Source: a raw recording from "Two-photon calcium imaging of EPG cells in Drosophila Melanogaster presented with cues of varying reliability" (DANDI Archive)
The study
The authors image EPG neurons, the head-direction (compass) cells of the Drosophila central complex, in head-fixed adult females walking on an air-supported ball. Cues are a bright stripe, wind, or both. The study asks how cue reliability shapes the head-direction signal, and how cues are combined and learned.

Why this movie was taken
It is one of many recordings across flies and cue blocks. Here wind is the only direction cue, in closed loop (it moves with the fly's own turns), before a block pairing stripe and wind. Genotype 60D05/GCaMP7f; brighter means more calcium, a proxy for activity. The protocerebral bridge, a row of glomeruli in which each half maps the full circle of directions, runs across the frame. Top: fluorescence, mean of 12 planes. Bottom: rise above each pixel's 20th percentile; leftover brain movement also shows. 183 frames, 0 to 59.49 s, about 0.33 s apart, each averaging 3 volumes; rigid motion correction, smoothing, fixed contrast; possibly rotated or mirrored; no scale. The excerpt had the most turning of three random ones: ball heading accumulates from 0 to 3242 degrees by 58.5 s, with brief pauses and small reversals.

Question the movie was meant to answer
Where along the bridge is EPG activity at each moment, and does it change as the fly turns with wind as its only direction cue?

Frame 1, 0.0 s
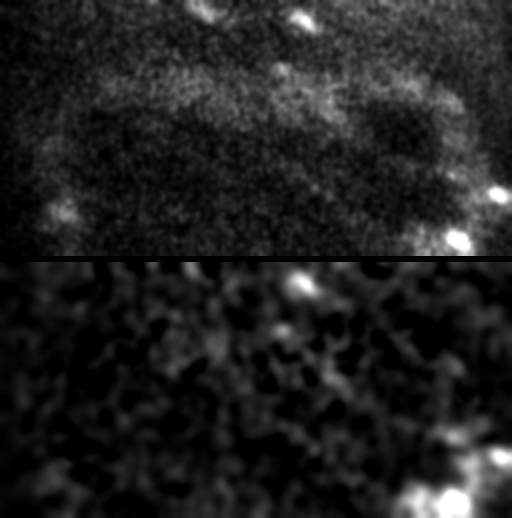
EPG neurons hold the fly's sense of heading. Each has dendrites in one wedge of the ellipsoid body, out of view here, and sends an axon to one glomerulus of the protocerebral bridge, which arches across this field with both lateral ends curving down. In other work, recurrent excitation and broad inhibition confine activity to one bump in the ring, seen in the bridge as two copies, one per half. Neurons carrying turning signals push the bump around (PMC5440168), while sensory inputs anchor it. Here the only external anchor is wind, thought to reach the ring from the antennae through wind-sensitive ring neurons (PMC9477501). The test is whether the bump travels as the fly turns through about nine rotations.

At this moment no bump can be placed. The strongest GCaMP7f rise lies beside one lateral end but outside the arch, in compact bright spots that are probably cell bodies and in the tissue around them. The neighbouring arm of the bridge is only about 7% above its baseline, and the midline region, the highest part of the arch, about 15%, with no matched pair. EPG activity is therefore weak or spread out, and one frame cannot show tracking.

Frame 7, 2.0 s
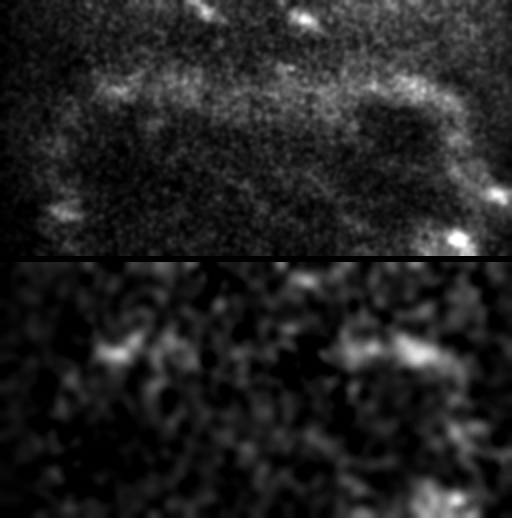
EPG activity has gathered in the middle of both bridge halves, giving the first convincing sign of the paired bump. Until 1.6 s the bridge shows only weak, diffuse activity, and the bright probable cell bodies beside one lateral end fade without the adjoining arm having held a clear peak. GCaMP7f then rises sharply between 1.6 and 2.0 s. The rise looks stronger in one half, with two adjoining patches, but relative to baseline both mid-halves rise by about 35 to 45%, so the difference is mostly brightness of labelling or imaging depth. Two mid-half peaks fit copies of one heading signal about half a bridge apart.

Recurrent excitation has probably built a bump out of weak activity, so no direction of travel can be given. Slow turning does not explain the dim start: the ball turned 94° in the first 1.5 s, about 63° per second, and bump amplitude rises with turning speed in other work (PMC5440168). A poorly defined compass or simply weak signal remain possible. Wind anchoring cannot be judged from a single position.

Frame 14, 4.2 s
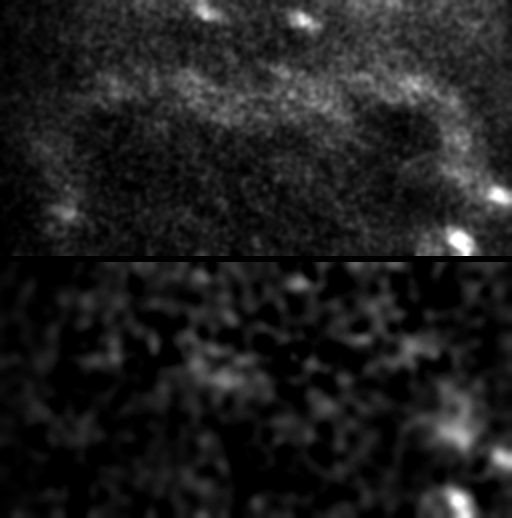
The EPG bump is now moving along the bridge, and both copies shift the same way. Up to 2.6 s the paired mid-half bump strengthened in place, with the weaker copy catching up. Both copies then dimmed by 3.3 s. From 3.3 to 4.2 s the calcium rise in the stronger half extended down the lateral arm as its mid-half peak faded, while a fainter patch in the other half appeared closer to the midline. Lateral in one half and medial in the other is what one heading signal should do, because the two halves repeat the compass in the same order.

The direction is unexpected. In this fly with only a stripe, and in wind-only recordings of two other flies, increasing ball heading carries the bump the other way, toward the midline in this half. That can be called the tracking direction. Here the ball turned steadily, 257 to 297° between 3.0 and 4.5 s, yet the bump moved laterally by roughly 90°, against tracking and further than the turn. Either the compass slipped or another input, possibly wind, pulled it. The probable cell bodies also brighten, but the medial partner makes movement alone an unlikely explanation.

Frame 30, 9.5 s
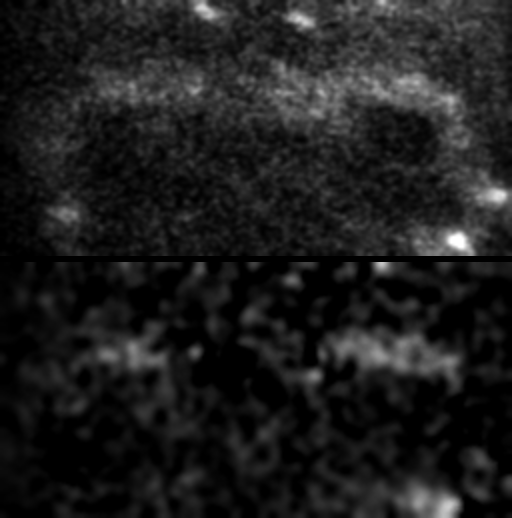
The EPG bump leaves the lateral arm and returns to mid-half, now in the tracking direction. Through 5.2 s GCaMP7f held the lateral position in the stronger half, while its partner near the midline brightened, supporting the paired shift noted earlier. The pair then became weak, with a faint shoulder patch near 6.5 s. From 7.8 to 8.5 s both copies moved together: activity passed from the upper lateral arm to mid-half in one, and from mid-to-medial toward lateral in the other. By 9.5 s there was little further travel, with the stronger copy broad and reaching slightly more medially.

Turning input probably recruits EPG neurons on the medial flank here. Between 4.5 and 9.5 s the ball turned about 195° without a recorded reversal, and the bump shifted roughly 160° medially, so size and direction both fit a compass following the fly. The preceding lateral shift is therefore the odd one, not this return. The weak phase still hides part of the path, and self-motion alone could produce it, so wind's share stays open.

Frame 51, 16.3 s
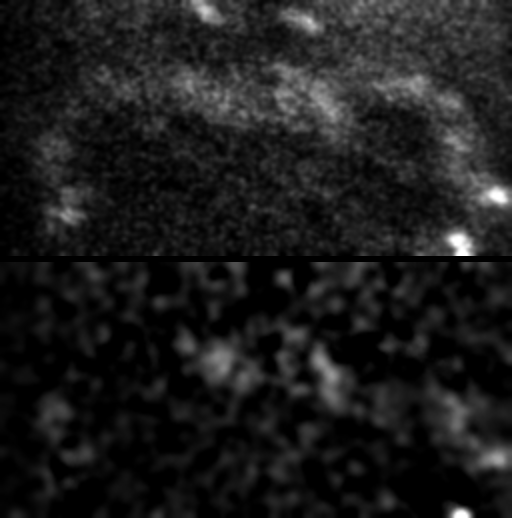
The EPG bump moves while the fly is almost still, so something other than turning shifts the compass. The ball turned fast up to 10.5 s, when GCaMP7f peaked mid-half in both halves, then stayed within 18° until 15 s. By 11.8 to 12.4 s the stronger copy had nevertheless moved to the shoulder and upper lateral arm while its partner spread toward the midline, a shift of roughly 90° against the tracking direction. It held that place steadily to about 14.5 s; a step back toward mid-half at 15.0 s is brief and may be noise.

By 16.3 s four weaker patches remain: a medial and a lateral one in each half, the lateral one opposite being faintest. Because each half holds the full circle, a bump at the map's edge should leave one end of a half and re-enter at the other, so this is probably one heading split across the seam. The ball had turned only about 17° more since 15.0 s. Lagging calcium after the fast turn would have carried the bump the other way. Drift of a loosely held bump, or wind pulling it toward a preferred place, could explain the movement; these frames cannot separate them.

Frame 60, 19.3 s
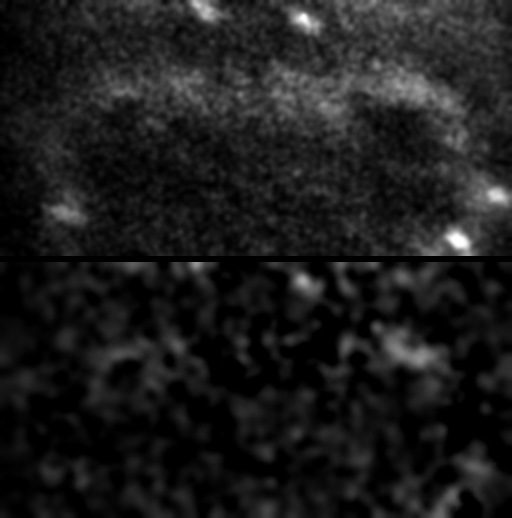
The EPG bump completes its crossing of the map's seam and re-enters the stronger half from the midline side, which supports reading the four patches at 16.3 s as one heading. Around 17.0 s the weaker half's medial patch peaks, alongside lateral activity in the stronger half. By 18.3 s the medial patch of the stronger half dominates and a faint lateral patch persists opposite, as wrap-around predicts. GCaMP7f then falls, and by 19.3 s the stronger copy sits mid-half with only a diffuse mid-half partner.

This travel runs against the tracking direction although the fly was turning, about 135° between 16.3 and 19.3 s. Since 10.5 s the bump has made roughly one lap, while the ball turned only about 155°, and for much of that time was still. The lap therefore is not evidence that the compass follows rotation: its size and its direction are both wrong. Either the bump was being displaced by wind or drift, or the weak frames near 18.7 s hide a step the other way, though the continuous sequence of patches argues against that.

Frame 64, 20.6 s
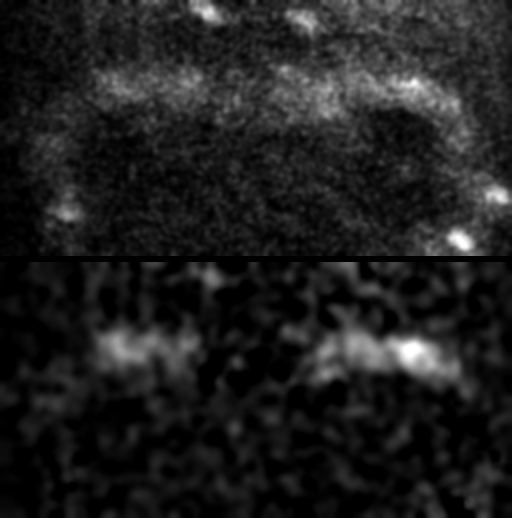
The EPG bump regains strength almost in place while the fly turns fast, so the encoded heading lags far behind the body. Both copies are weak and patchy until 19.9 s. GCaMP7f then rises in both mid-halves at 20.3 s and again by 20.6 s, with the stronger copy peaking near where it sat at 19.3 s and a dimmer flank reaching toward the midline. From 19.5 to 21.0 s the ball turned 180°, about 120° per second, yet to 20.6 s the bump moved by about one glomerulus or less. The bright probable cell bodies do not brighten with it, and the two halves rise together, so brain movement is an unlikely cause.

Recurrent excitation probably rebuilt the bump around neurons still slightly active. Fast turning may have helped, as in other work, and the medial flank is where tracking would recruit neurons next. Strong mid-half peaks also appeared around 2.6 and 10.5 s, during or just after fast turns. Amplitude could instead depend on position through wind direction, labelling or imaging depth; three cases are too few to tell.

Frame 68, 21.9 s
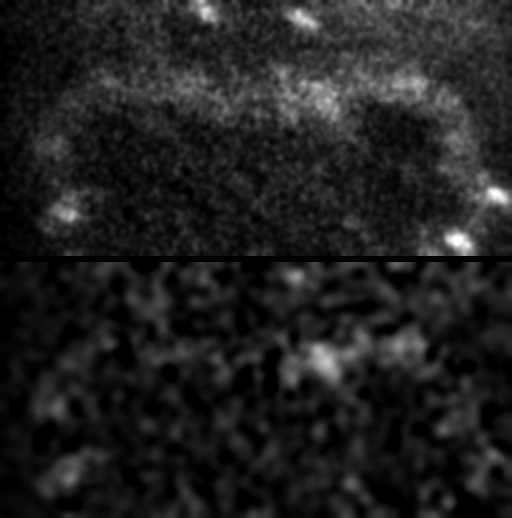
The EPG bump weakens and shifts toward the midline in the stronger half, following the fly's turn in the tracking direction. GCaMP7f's sharp mid-half peak flattens by 20.9 s into a band extending medially. A medial patch stands out by 21.2 s, weakens at 21.6 s, and is the strongest rise by 21.9 s, with residual mid-half activity. In the other half, the mid-half copy persists to 21.6 s and then fades, leaving faint activity on the lateral arm. Medial in one half and lateral in the other fits one shifting heading, although the lateral-end patch beside a probable cell body could reflect brain movement.

Turning input probably favoured neurons on the medial flank already active at 20.6 s, while calcium decayed at the old peak. The ball turned on without reversing, close to 90° in this interval, and the bump moved roughly 50°, so direction agrees but the compass under-rotates or lags. The gradual shift resembles that at 7.8 to 8.5 s, also during continued turning. Self-motion alone could produce both, so wind anchoring remains untested.

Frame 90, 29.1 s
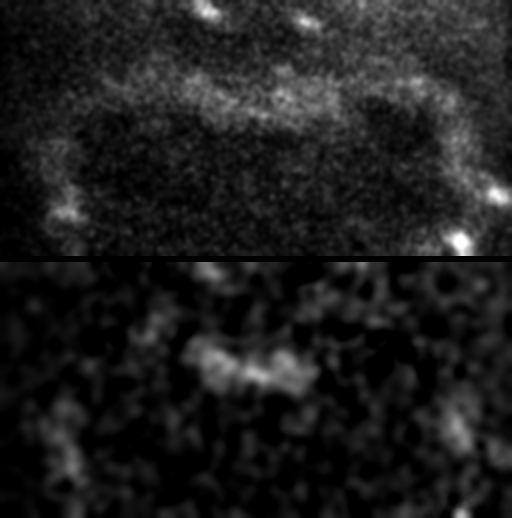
The EPG bump drifts within one region for several seconds and then relocates to the map's seam while the fly is nearly still. GCaMP7f stays medial in the stronger half to 23.2 s, with faint lateral activity opposite. By 24.2 s both copies are weak, with rises near the shoulders, and they remain diffuse at 25.5 s. At 26.5 s a clear pair peaks mid-half, then shifts medially by 27.8 s as the ball turns, the tracking direction. By 29.1 s that band is gone: activity spans the midline, with a patch on each lateral arm, as one heading split at the map's edge predicts.

The ball turned about 410° from 21.9 to 29.1 s, more than one rotation, but the visible bump stayed between mid-half and medial for most of it, so it did not rotate with the fly unless travel hid in the weak frames. The final move is at least 120°, yet the ball changed by only about 5° between 28.1 and 29.1 s. Turning cannot have driven it. The old bump probably lost drive and a new one formed elsewhere, perhaps where wind input favoured it; the dim frames between, when brain movement may also contribute, hide the path.

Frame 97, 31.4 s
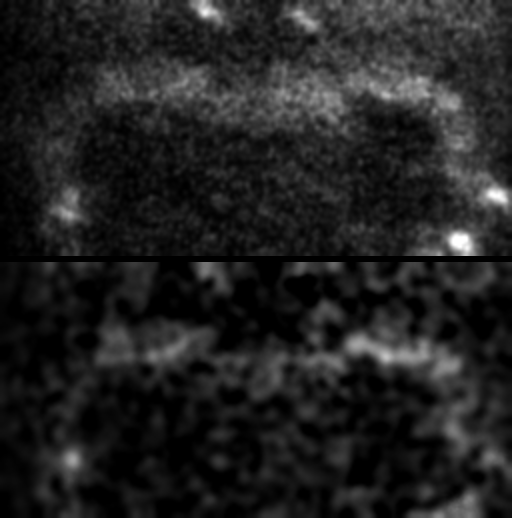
The EPG bump shifts slightly at the map's seam during a pause, then reappears mid-half as the fly turns fast. Through 29.7 s, GCaMP7f marks the weaker half's medial end and the stronger half's lateral arm. At 30.1 s the pattern swaps, with a compact medial patch in the stronger half and a faint lateral one opposite, a shift of under a glomerulus to about one. The ball barely moved then and even reversed by 16°, which could account for part of it. Both copies are then weak until 31.1 s, when the stronger half's shoulder begins to rise, and by 31.4 s broad bands fill both mid-halves.

The ball turned about 200° between 30.0 and 31.4 s. The bump could have travelled about 165° in the tracking direction, entering by arm and shoulder, or about 195° the other way, entering medially. The shoulder rising before mid-half favours tracking, but activity is too weak to settle it. Averaging within a frame covers about one glomerulus at this speed, so the dimming more likely reflects weaker drive or lagging calcium in newly recruited neurons than blur. Wind anchoring is still untested.

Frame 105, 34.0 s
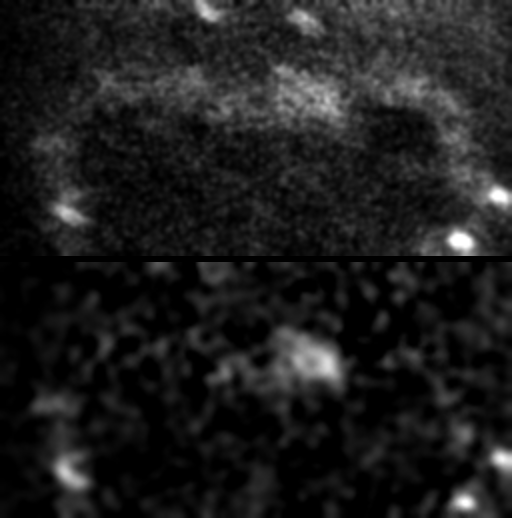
The EPG bump returns to the map's seam, finishing a swing or lap begun at 30.1 s. GCaMP7f occupies both mid-halves to 32.0 s, when the stronger half's shoulder is brightest. By 32.4 s those peaks have faded, and weaker activity occupies the stronger half's lateral arm and the region around the midline. This split persists through 33.7 s, when the medial band reaches into the weaker half. By 34.0 s activity has condensed into one strong medial patch in the stronger half, with a faint partner on the opposite lateral arm.

The ball turned 340° between 30 and 33 s, about 113° per second, then stopped, so the bump is back near the seam just as the fly is back near its earlier heading. A full lap in either direction would give this, and so would a swing out and back; the weak activity on both flanks does not decide. The lingering at the seam from 33 s coincides with the fly's stop. Brain movement distorts the probable cell bodies at 34.0 s, so the faint lateral partner is less secure. Return to the same place at the same heading fits an anchored compass, but one case can be chance.

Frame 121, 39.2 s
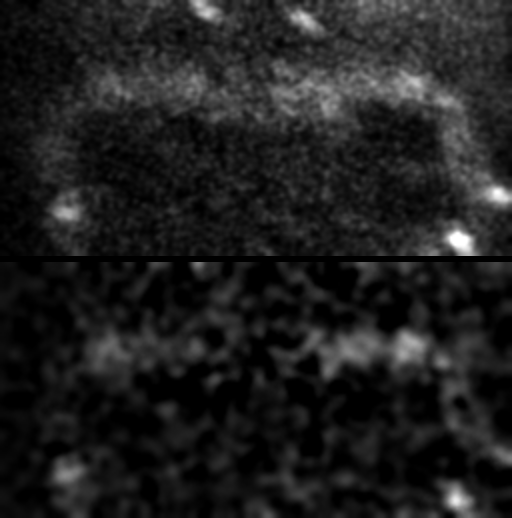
The EPG bump holds at the map's seam while the fly pauses, then leaves it when turning resumes. From 34.0 to 36.6 s, GCaMP7f spreads from the stronger half's medial end across the midline, while both lateral arms rise. The stronger half's arm signal climbs by 36.6 s, a drift of roughly half a glomerulus that is undone by 37.6 s, when the pattern again favours that half's medial patch and the opposite arm. Almost all activity is gone at 38.2 s; by 39.2 s a broad band runs from mid-half to shoulder, with a weaker partner at the opposite shoulder and mid-half.

The ball changed by no more than 15° between 33 and 36 s, so a stationary bump is what a working compass should show, held by recurrent excitation. It stayed put through the first 64° of new turning to 37.5 s, which suggests lag. As the ball then turned about 170° by 39.2 s, the bump went dark and re-formed roughly 150° away; the medial-to-shoulder order fits travel against the tracking direction, but the dark frames hide the path. The bump is bright while the fly stands almost still, so fast turning is not needed for a strong bump.

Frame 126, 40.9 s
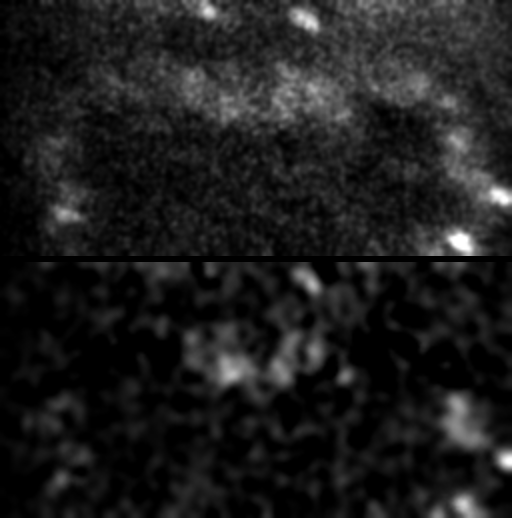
The EPG bump moves from mid-half toward the map's seam in a clear continuous shift, but against the tracking direction. In the stronger half, GCaMP7f slides from mid-half and shoulder at 39.6 s to shoulder and upper arm at 39.9 s. Shoulder and arm are active together at 40.2 s, and by 40.9 s only the arm remains. The other half's copy moves in step, from its shoulder at 39.9 s through a mid-to-medial position to the midline. A weaker medial rise in the stronger half from 40.5 s is probably the leading edge wrapping around.

The overlap suggests EPG neurons ahead of the bump are recruited while calcium decays behind. Covering roughly three glomeruli in 1.7 s implies about 80° per second, while the ball turned about 60° per second with no recorded reversal. Speed is similar but the sign is opposite to that seen with a stripe, so turning input alone is a poor explanation; a pull by wind toward the seam position is one guess. A probable cell body beside the arm also brightens, but shoulder loss and the matching partner argue against brain movement alone.

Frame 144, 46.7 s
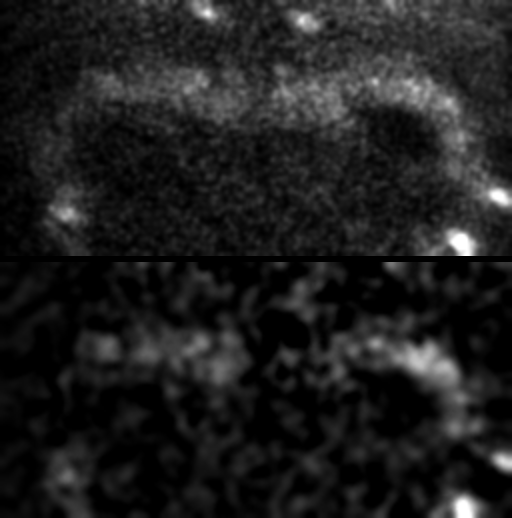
The EPG bump crosses the map's seam, holds there while the fly pauses, then moves to the shoulder as turning resumes. By 41.8 s GCaMP7f peaks medially in the stronger half with a faint partner on the opposite lateral arm, confirming that the medial rise at 40.9 s was the leading edge wrapping around. From 42.8 to 44.8 s activity straddles the midline and occupies both arms, as one heading split across the seam would. All patches weaken by 45.8 s. The stronger half's arm and then shoulder rise, and by 46.7 s the shoulder peaks, with a broad, weaker band opposite.

The ball turned only about 20° between 42 and 45 s, so this hold, like that at 34.0 to 37.6 s, reflects a fly that had stopped turning. Both pauses fall at nearly the same ball heading, one full turn apart, and the bump sits at the seam in both, which fits an anchored compass. From 45.8 to 46.7 s the ball turned about 100° and the bump went from arm to shoulder by a similar amount, in the tracking direction. Turning input probably drove this step; a fast lap the other way would be too large for the turn.

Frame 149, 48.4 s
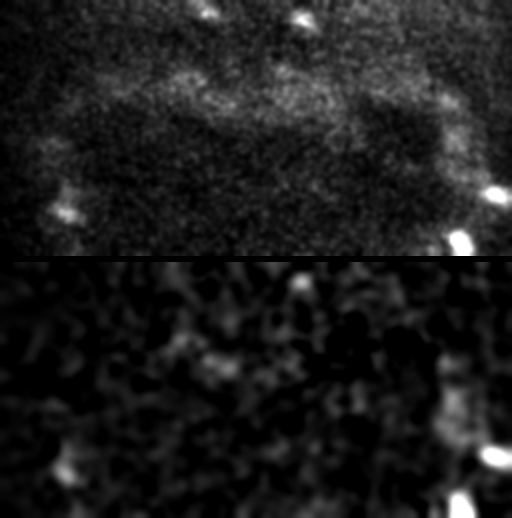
The EPG bump first finishes its tracking step toward mid-half, then swings back toward the map's seam, with both copies moving in step. GCaMP7f peaks at 47.1 s, mid-half to shoulder in the stronger half and mid-half in the other, slightly medial to the peak at 46.7 s. By 47.4 s activity spans the shoulder and lateral arm while the partner moves medially. At 48.0 s only the arm and a medial patch opposite remain, and by 48.4 s both have dimmed with little further travel.

The ball turned the same way throughout, about 130° from 46.7 to 48.4 s, easing at the end. The bump cannot have been following it both times: the step to mid-half fits tracking, while the return of roughly 70° to the arm does not. Opposing influences probably act on the ring, with turning input pushing one way and something else, possibly wind direction, pulling the bump back toward the seam.

The stronger half's medial end stays quiet, and the opposite lateral brightening sits at a probable cell body, so a wrap across the seam is not established.

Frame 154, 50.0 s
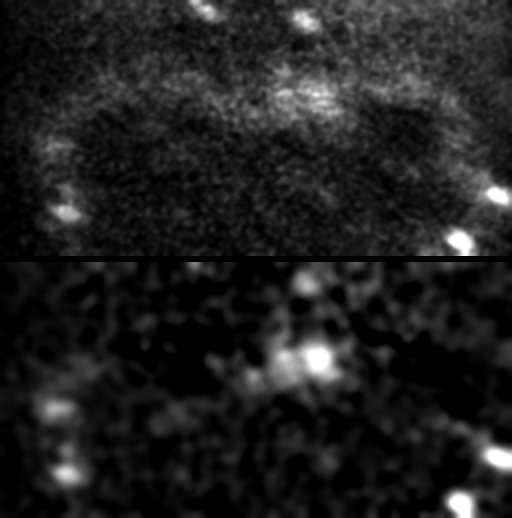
The EPG bump crosses the map's seam, settling the wrap left open at 48.4 s. Through 49.0 s the signal is weak, with GCaMP7f lingering on the stronger half's arm. By 49.4 s that arm and the tissue around the midline are active together. At 49.7 s the arm signal retreats to its tip while medial patches in both halves and the opposite arm rise. By 50.0 s the stronger half's medial patch dominates, with a partner on the opposite arm that is separable from the probable cell body there, so more secure than at 34.0 s.

Recurrent excitation probably sharpened the new peak while inhibition silenced the old one: the arch beside the peak is dark. The crossing, roughly 100° since 48.4 s, again runs against the tracking direction while the ball turned about 65°. Since 41.8 s the ball has turned about 410°, but the bump stepped to mid-half and came back, so it shows no net lap. The fly's heading at 49.5 s is close to that of the two pauses at the seam, so place may follow heading even when the path does not. Whether wind sets that place is unresolved.

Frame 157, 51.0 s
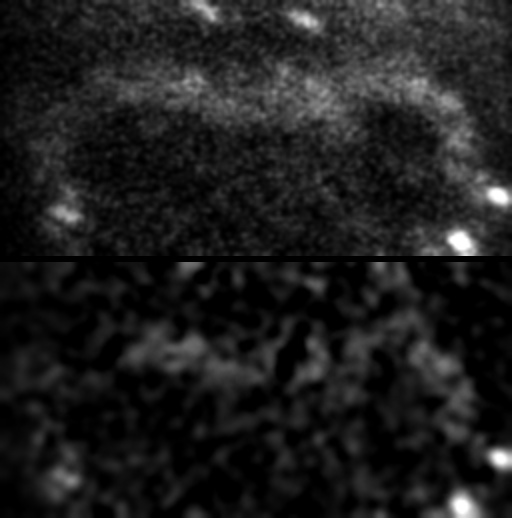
The EPG bump collapses at the medial end of the stronger half, and weak activity reappears away from it, so the heading signal changes position while poorly defined. GCaMP7f still marks the medial patch at 50.3 s, dimmer, as its partner on the opposite arm fades. By 50.7 s only faint activity remains around the midline and on the stronger half's arm. At 51.0 s weak bands occupy that half's shoulder and arm, and mid-half to medial glomeruli opposite, a pairing close to that at 40.2 s.

The sharp bump probably lost drive, so inhibition of other EPG neurons eased; the arch, dark beside the peak at 50.0 s, is now more evenly lit. The ball turned about 70° in this second. A step of roughly 120° across the seam in the tracking direction fits the faint arm activity at 50.7 s and the absence of a mid-half peak on the way; travel the other way would need over 200°. The tracking step is therefore favoured, though the signal is too weak to prove it. Wind's role remains unresolved.

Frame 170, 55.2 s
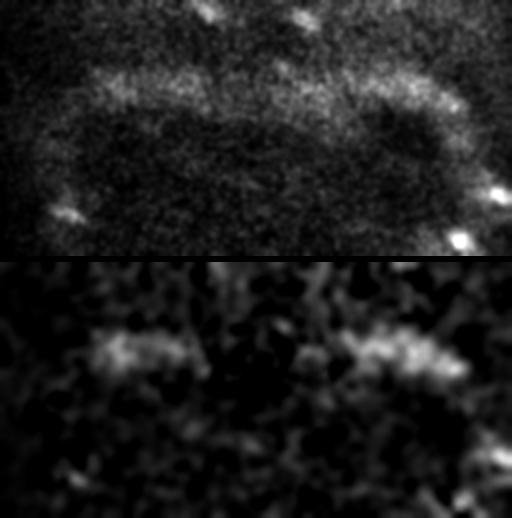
The EPG bump rebuilds at the stronger half's shoulder and then rocks around it while the fly makes more than a full rotation. By 51.6 s GCaMP7f rises sharply there with a tail down the arm. By 52.3 s the tail has shrunk, activity extends toward mid-half, and the partner has moved laterally, a paired shift in the tracking direction. At 53.0 s both copies move the other way, to the arm in one half and medially in the other. Signal is weak at 53.9 s, then strengthens at shoulder and upper arm by 54.6 s and spreads toward mid-half by 55.2 s, while the partner is again lateral.

Recurrent excitation probably re-formed the bump. Turning input can explain the shifts toward mid-half, but not the swing to the arm, because the ball turned one way throughout, about 410° from 51.0 to 55.2 s. The bump's excursions span only about 90° and end near where they began. A hidden lap is unlikely: it would have to fit into about one weak frame. The compass therefore slipped badly against the body here. What pulls the bump back each time, wind or the ring's own bias, cannot be read from the frames.

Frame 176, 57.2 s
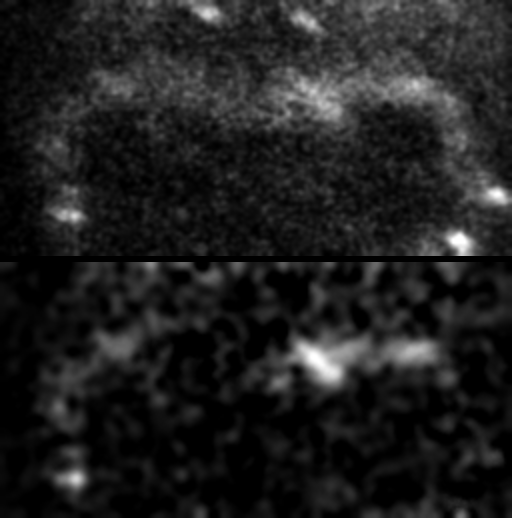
The EPG bump strengthens at the shoulder and then travels toward the midline in the stronger half and laterally in the other, the tracking direction. GCaMP7f holds a sharp shoulder peak there from 55.6 to 56.2 s. The band then extends medially, with comparable shoulder and medial patches at 56.9 s, and by 57.2 s the medial patch dominates. The partner shrinks to the opposite shoulder, then fades as its arm rises; that arm's tip also holds a probable cell body, so it is weaker evidence.

Turning input probably recruited EPG neurons on the medial flank while shoulder calcium decayed. No dim phase hides the shift. The bump's centre moves roughly 75° from 55.2 to 57.2 s, while the ball turned about 185° in the same sense as before, so the direction agrees with stripe-driven tracking in this fly but the compass covers less than half the turn. Part of the change is a broadening, because the shoulder stays active. Self-motion input alone could produce this, so wind anchoring remains untested.

